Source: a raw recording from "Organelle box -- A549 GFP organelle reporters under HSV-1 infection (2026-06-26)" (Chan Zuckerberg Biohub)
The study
Live human A549 lung adenocarcinoma cells, each well carrying one GFP-tagged organelle marker (NPM1, H2BC21, SLC3A2, ACTB, G3BP1 or CLTA), are filmed uninfected or with mCherry-tagged herpes simplex virus 1 (HSV-1) at MOI 3. The collection pairs organelle reporters with label-free phase, viral and DNA signals.

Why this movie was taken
It is one of 32 virus-treated CLTA fields (wells B6, C6); nine uninfected fields (A6) are controls. It was not chosen for its content and may be uneventful. Top left: GFP-CLTA, marking clathrin-coated vesicles, as a maximum projection that may not span the cells' whole depth. Top right: phase reconstructed from brightfield, one plane. Bottom left: viral mCherry, which fills infected cells, one plane. Bottom right: Hoechst (DNA), one plane. Spinning-disk confocal, 0.352 µm per pixel. Seven frames, at 0, 3, 6, 9, 12, 15 and 18 h after virus addition; cells can move, divide or detach unseen between frames. Fluorescence is shown with gamma 0.7 and fixed contrast; the brightest parts can saturate. Bleaching, drift and focus are uncorrected. Fields of one well may overlap and are not independent replicates.

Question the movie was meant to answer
Over 18 h after virus addition, what, if anything, changes in the clathrin marker, cell appearance, viral mCherry and DNA stain, and when and in which cells?

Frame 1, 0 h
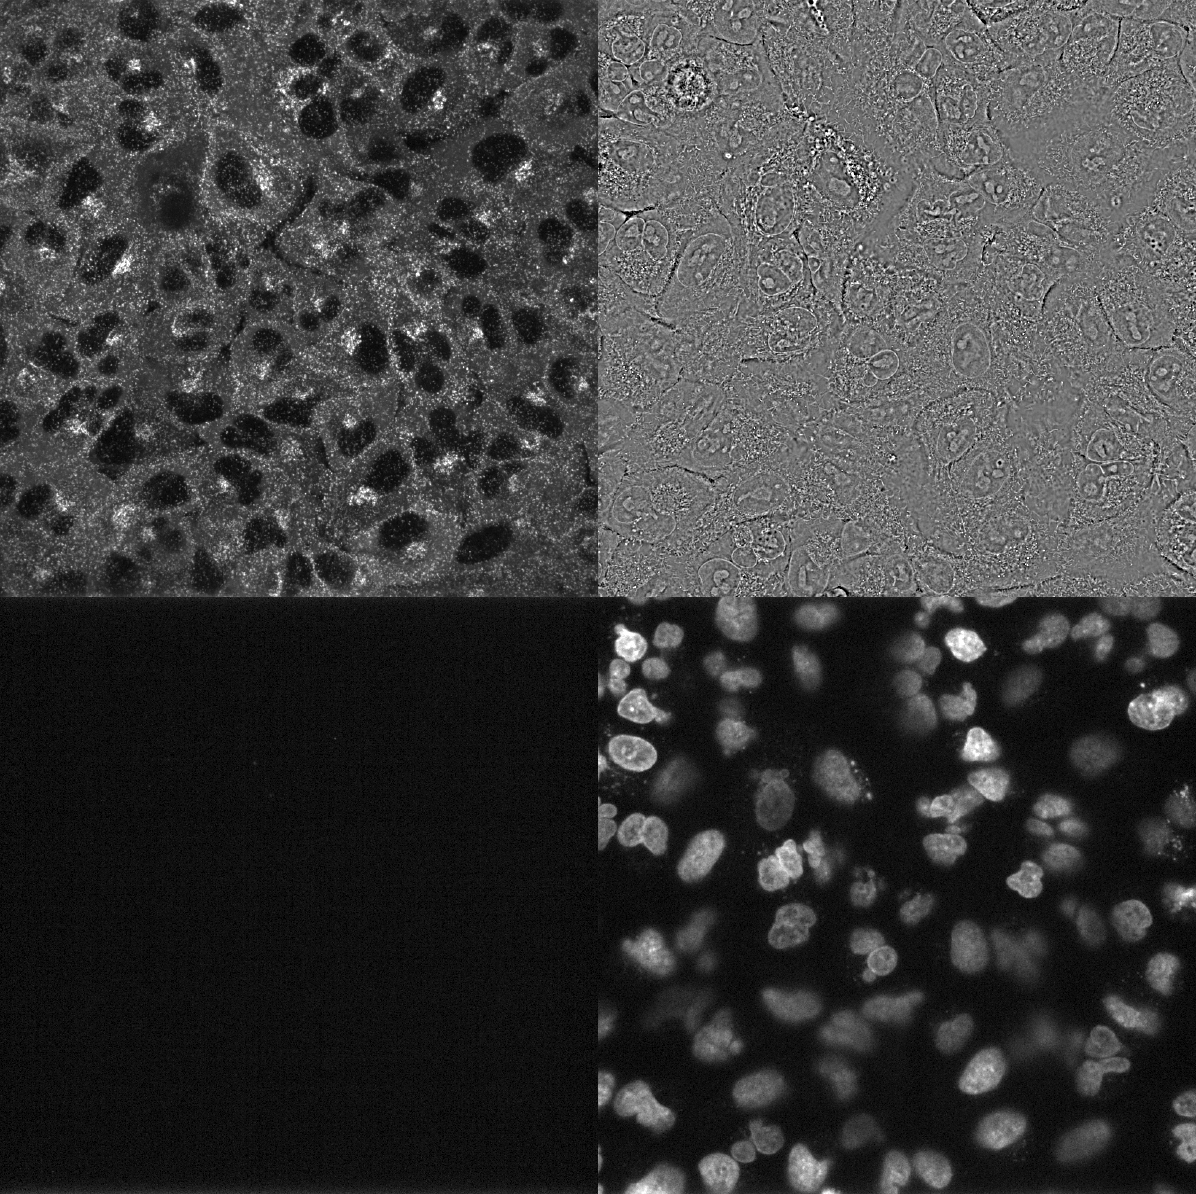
These A549 cells form a nearly confluent epithelial sheet with the usual distribution of clathrin, and there is no sign yet of viral gene expression. Clathrin light chain A helps build the coats that bud vesicles from the plasma membrane during endocytosis and from the trans-Golgi network and endosomes. GFP-CLTA matches both pools: fine puncta are scattered through each cell, and a brighter cluster sits beside many nuclei, probably trans-Golgi and recycling endosomes. The diffuse haze is probably unassembled clathrin, and nuclei exclude it. One cell in the upper left carries much less marker, so expression varies between cells.

HSV-1 delivers its genome to the nucleus, replicates there, and in other work remodels chromatin, Golgi and endosomal membranes as virions assemble. The experiment asks whether this disturbs the clathrin pools, and in which cells. At MOI 3, about 95% of cells should receive infectious virus if it is evenly distributed.

At 0 h mCherry is at background apart from a few faint specks of uncertain origin, as expected before the reporter is made. Cells are mostly flat with clear nucleoli; one is rounded and granular. A small, intensely stained nucleus at the bottom edge is probably a cell already dying. Many nuclei are already lobed or clustered with small satellites, so such shapes cannot later be blamed on virus by themselves.

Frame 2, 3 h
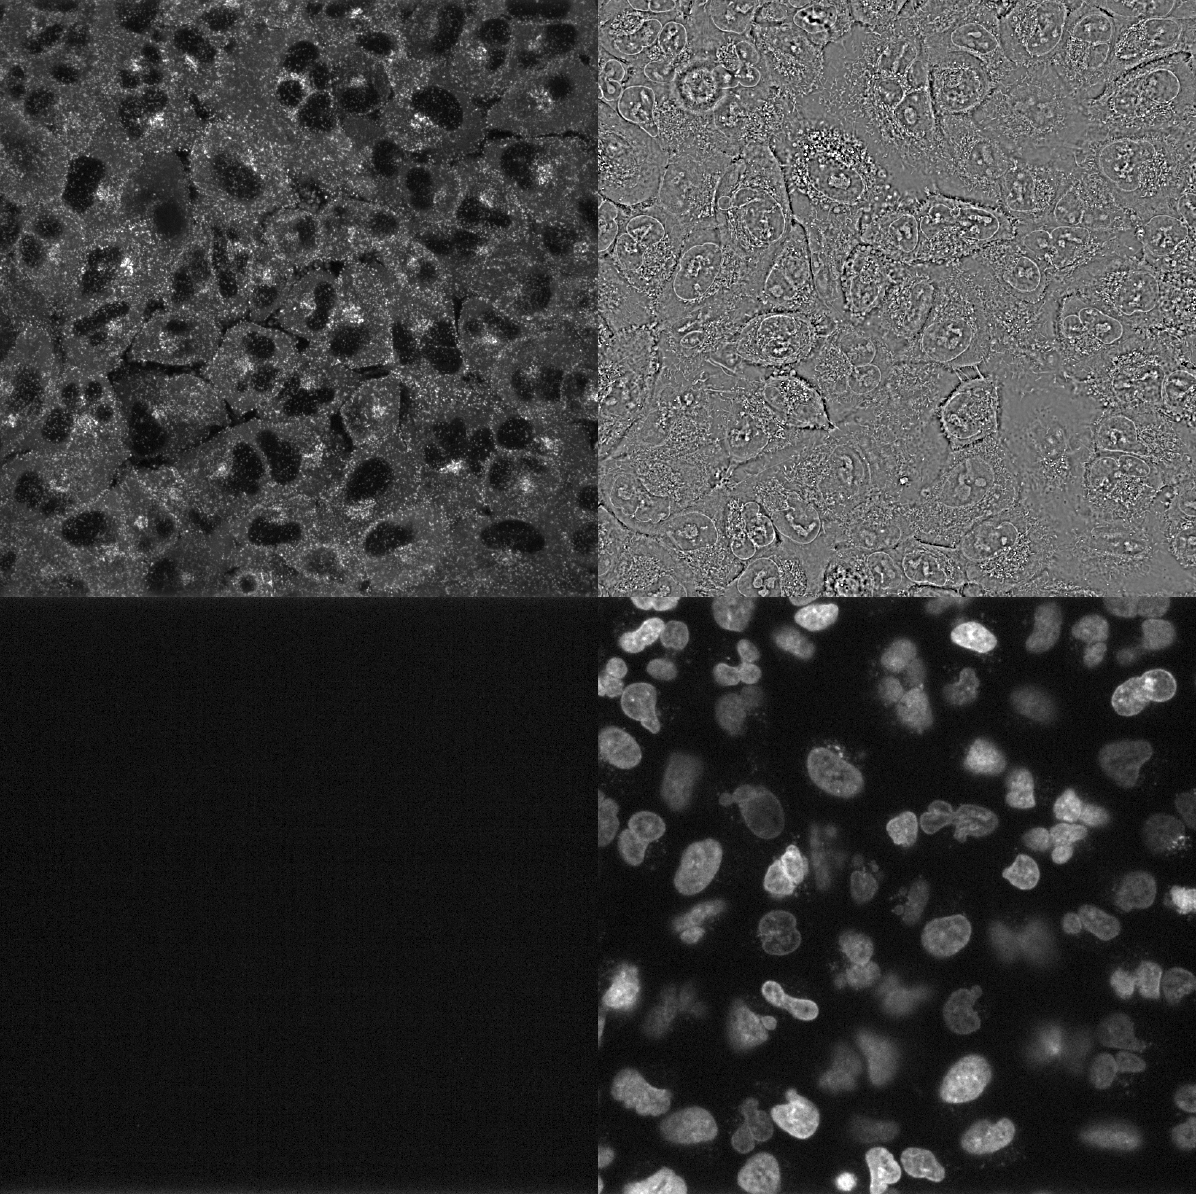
The sheet has begun to loosen before any viral reporter appears. Dark slits have opened between cells, mainly left of centre, and more cells have sharply outlined edges in phase, so some are probably pulling back from their neighbours. Early viral effects on the cytoskeleton and adhesion could do this. Ordinary migration or the medium change is less likely, because uninfected sheets filled their gaps over the same interval, although those were sparser to begin with.

Clathrin puncta remain across the cells, so coat assembly has not collapsed. Many juxtanuclear clusters look dimmer and more dispersed, and compact ones are slightly fewer. This could be an early redistribution of trans-Golgi and endosomal coats, but the change is small and focus differs.

mCherry is still at background and the 0 h specks are gone, so they were not early reporter expression. In other work, HSV-1 genomes reach nuclei and immediate-early genes start by this time, so silence does not mean cells are uninfected. A few nuclei show a clearer DNA rim around a dimmer interior, but one already did at 0 h and focus is sharper now. The small, intensely stained nucleus at the bottom, in a granular cell, was already there at 0 h, so it is probably a cell dying from a cause that predates infection.

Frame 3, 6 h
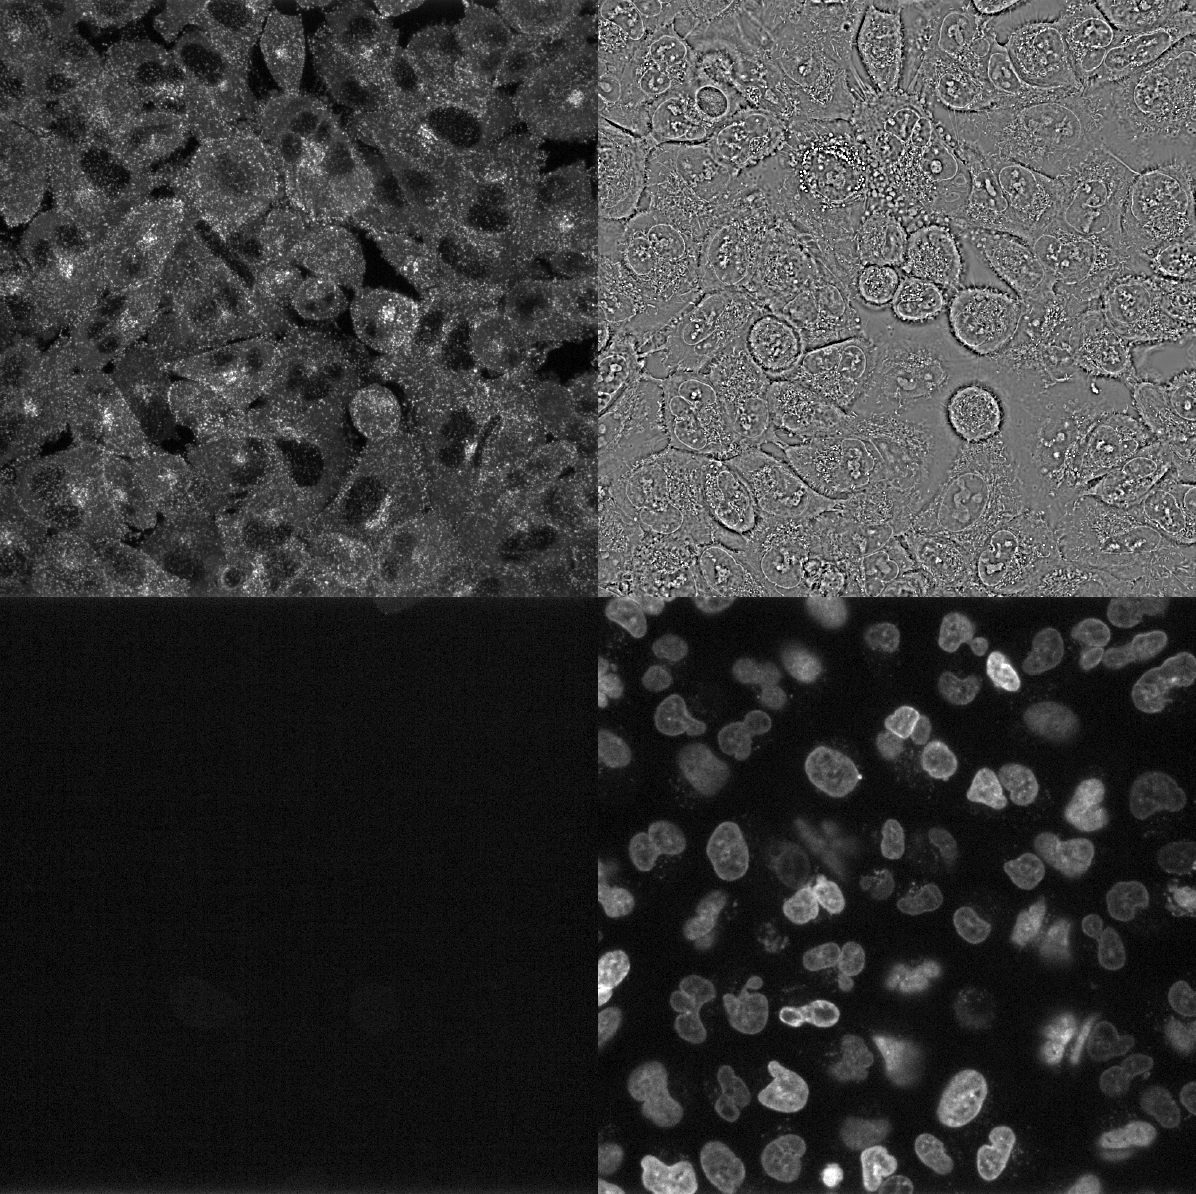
Viral gene expression is now just detectable. mCherry rises slightly above background in about five cells: one below and left of centre, one rounded cell right of it, one at the top edge, and two fainter ones at lower left and at the bottom edge. The first has the dumbbell nucleus whose DNA rim was already visible at 3 h; its rim is now brighter around a dim interior. In other work, growing HSV-1 replication compartments push host chromatin outward like this (PMC6832731), but one cell is only suggestive.

Rounding outpaces the reporter. Several central cells have drawn in and the gaps have widened, yet most rounded cells lack visible mCherry. Those with clear nuclei show no condensed chromosomes, so mitosis is unlikely; early infection weakening adhesion is plausible, and uninfected sheets were still closing their gaps at this time.

Rounded cells hold denser clathrin signal, partly because they are thicker. Bright juxtanuclear clusters remain in many cells, but compact ones have continued to thin out, from about 46 at 0 h to 31, while uninfected fields kept theirs. The trans-Golgi and endosomal pool is therefore probably beginning to disperse before most cells show reporter. The compact nucleus at the bottom persists, favouring death over mitosis.

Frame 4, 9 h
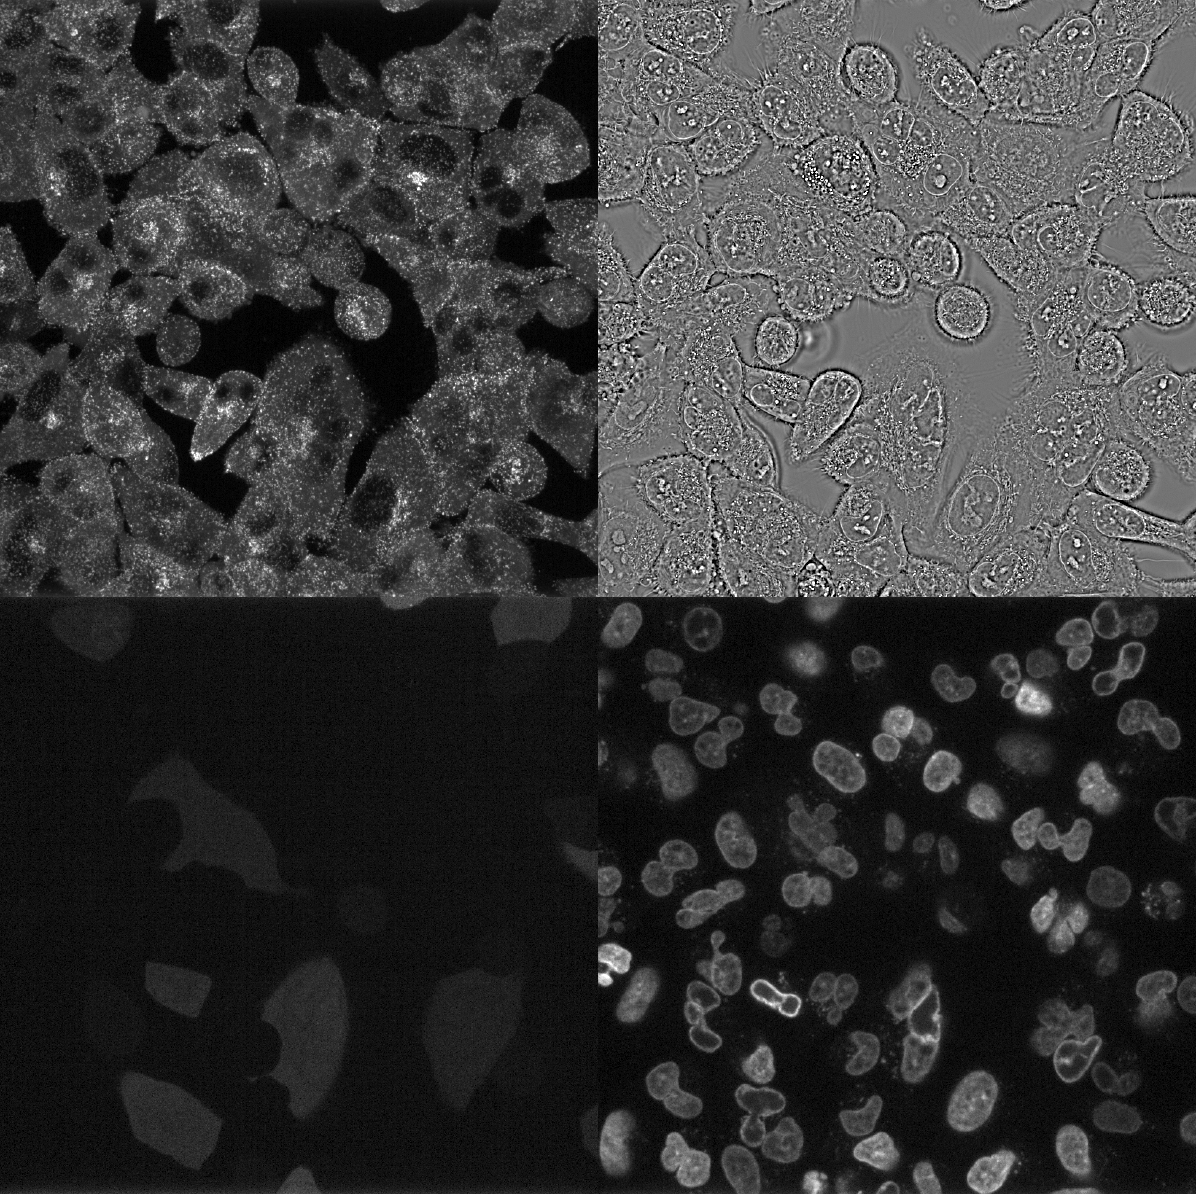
Infection has now moved into clear viral gene expression, but in a minority of cells. About seventeen carry mCherry above background, up from about five at 6 h, and their levels differ more than tenfold, consistent with cells starting expression at different times. In other work at MOI 5, onset differed between cells by more than 3 h (PMC5671993).

In most of these cells the nucleus is emptying of DNA stain and keeping a thin bright rim, sometimes with strands across the interior. The dumbbell nucleus, only suggestive at 6 h, now shows this sharply, and several other reporter-positive cells match it. This pairing strengthens the case for viral replication compartments pushing host chromatin outward, although the large reporter-positive cell left of the central gap lacks a clear rim.

The sheet retracts most abruptly now: bare substrate grows from about 1% of the field to 11%. Most rounded cells still lack clear mCherry while many positive cells remain spread. Uninfected sheets do not retract, so exposure to virus is probably the cause, but retraction does not track reporter level.

Clathrin puncta persist in positive cells. Several show scattered puncta without a compact juxtanuclear cluster, but some cells still dark for mCherry do too. Such cells could be infected and not yet expressing, so dispersal cannot be tied to reporter in single cells.

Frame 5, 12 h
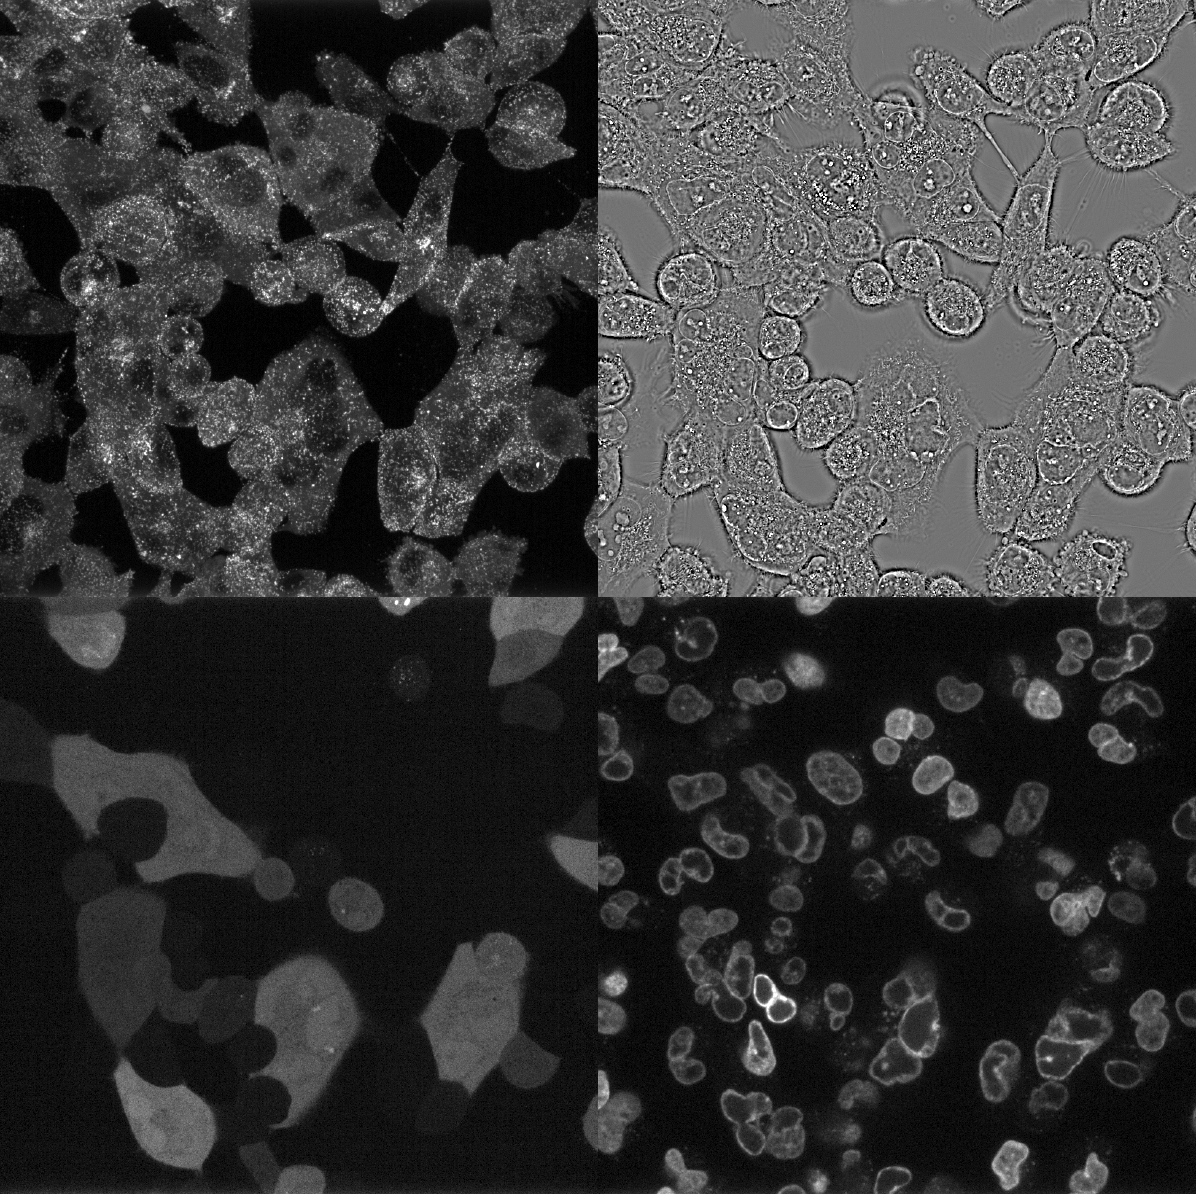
Viral expression has both strengthened and spread: the 9 h positive cells carry much more mCherry, and about thirty-three cells now exceed background, roughly twice as many as at 9 h. Their range of levels still fits staggered starts, though late-positive cells could be delayed first infections or secondary ones.

DNA rims around dim interiors are now common. They are especially clear in the dumbbell nucleus and the large central cell, consistent with expanding replication compartments displacing host chromatin.

mCherry also begins to collect in bright puncta in a few cells: an upper-right rounded cell with little diffuse signal, rounded cells near the central gap, and the large central cell, where they overlie the emptied nucleus.

Several rounded cells around the central gap that were faint or negative at 9 h now carry mCherry, so rounding can precede detectable reporter. The brightest cells nevertheless remain largely spread. The sheet has broken into clumps joined by thin strands, probably retraction fibres or stretched contacts, and bare substrate has doubled to about 24% of the field.

In the large central cell, clathrin's central concentration has dispersed into scattered puncta, while a reporter-negative spindle cell keeps a compact cluster. Across the field compact clusters have fallen to about sixteen, from twenty-nine at 9 h, while uninfected cells keep theirs. Golgi or endosomal remodelling is likely, although some positive cells retain clusters.

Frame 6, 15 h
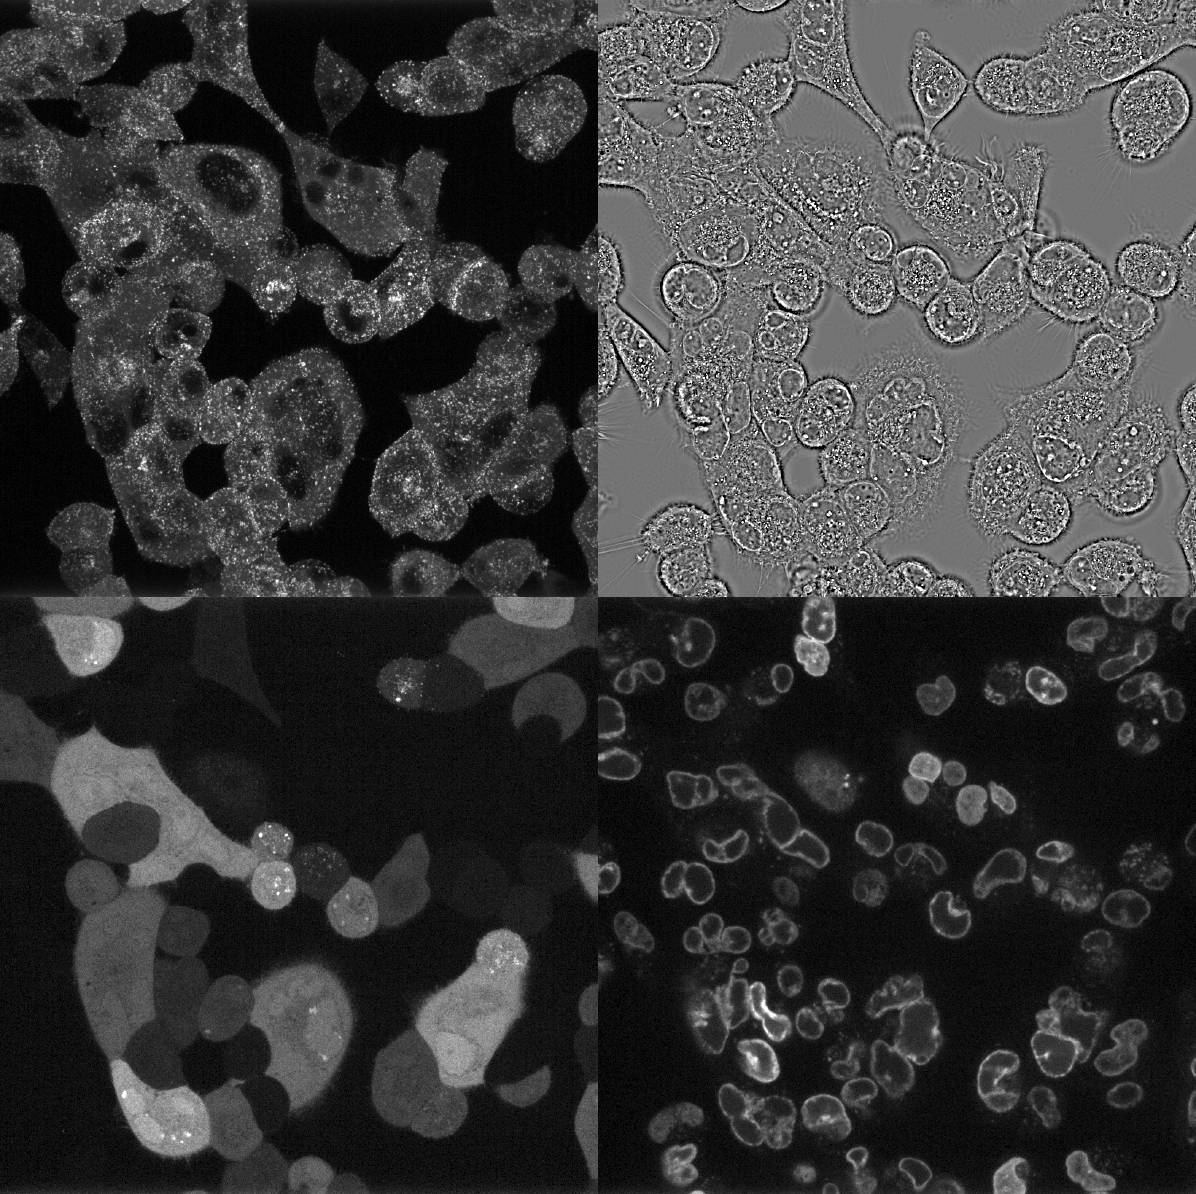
Viral expression keeps rising and recruiting cells. The 12 h positive cells are brighter, and about fifty now exceed background, most of those in view, including several that were dark or barely detectable, such as the cell nestled in the large upper-left positive one. Spread from earlier-infected neighbours is now plausible on HSV-1's known timescale, but delayed first infections would look the same. Bright cells still retain diffuse mCherry, so widespread membrane rupture has not begun.

The mCherry puncta first seen at 12 h are brighter and occur in more cells, especially small rounded cells along the central chain. The upper-right cell has strong puncta over modest diffuse signal, so they do not simply follow expression; its DNA stain is now broken into granular clumps, so it may be dying. In the large central cell the puncta still overlie the emptied nucleus. No single compartment fits all of them: lysosomal or autophagic accumulation, debris uptake or intranuclear protein aggregates are guesses.

DNA rims around emptied interiors are widespread, in about half the measurable nuclei, and the large central cell's spread margin has drawn in. Clathrin puncta persist. A newly positive cell at lower right keeps its central cluster, so expression does not promptly disperse it.

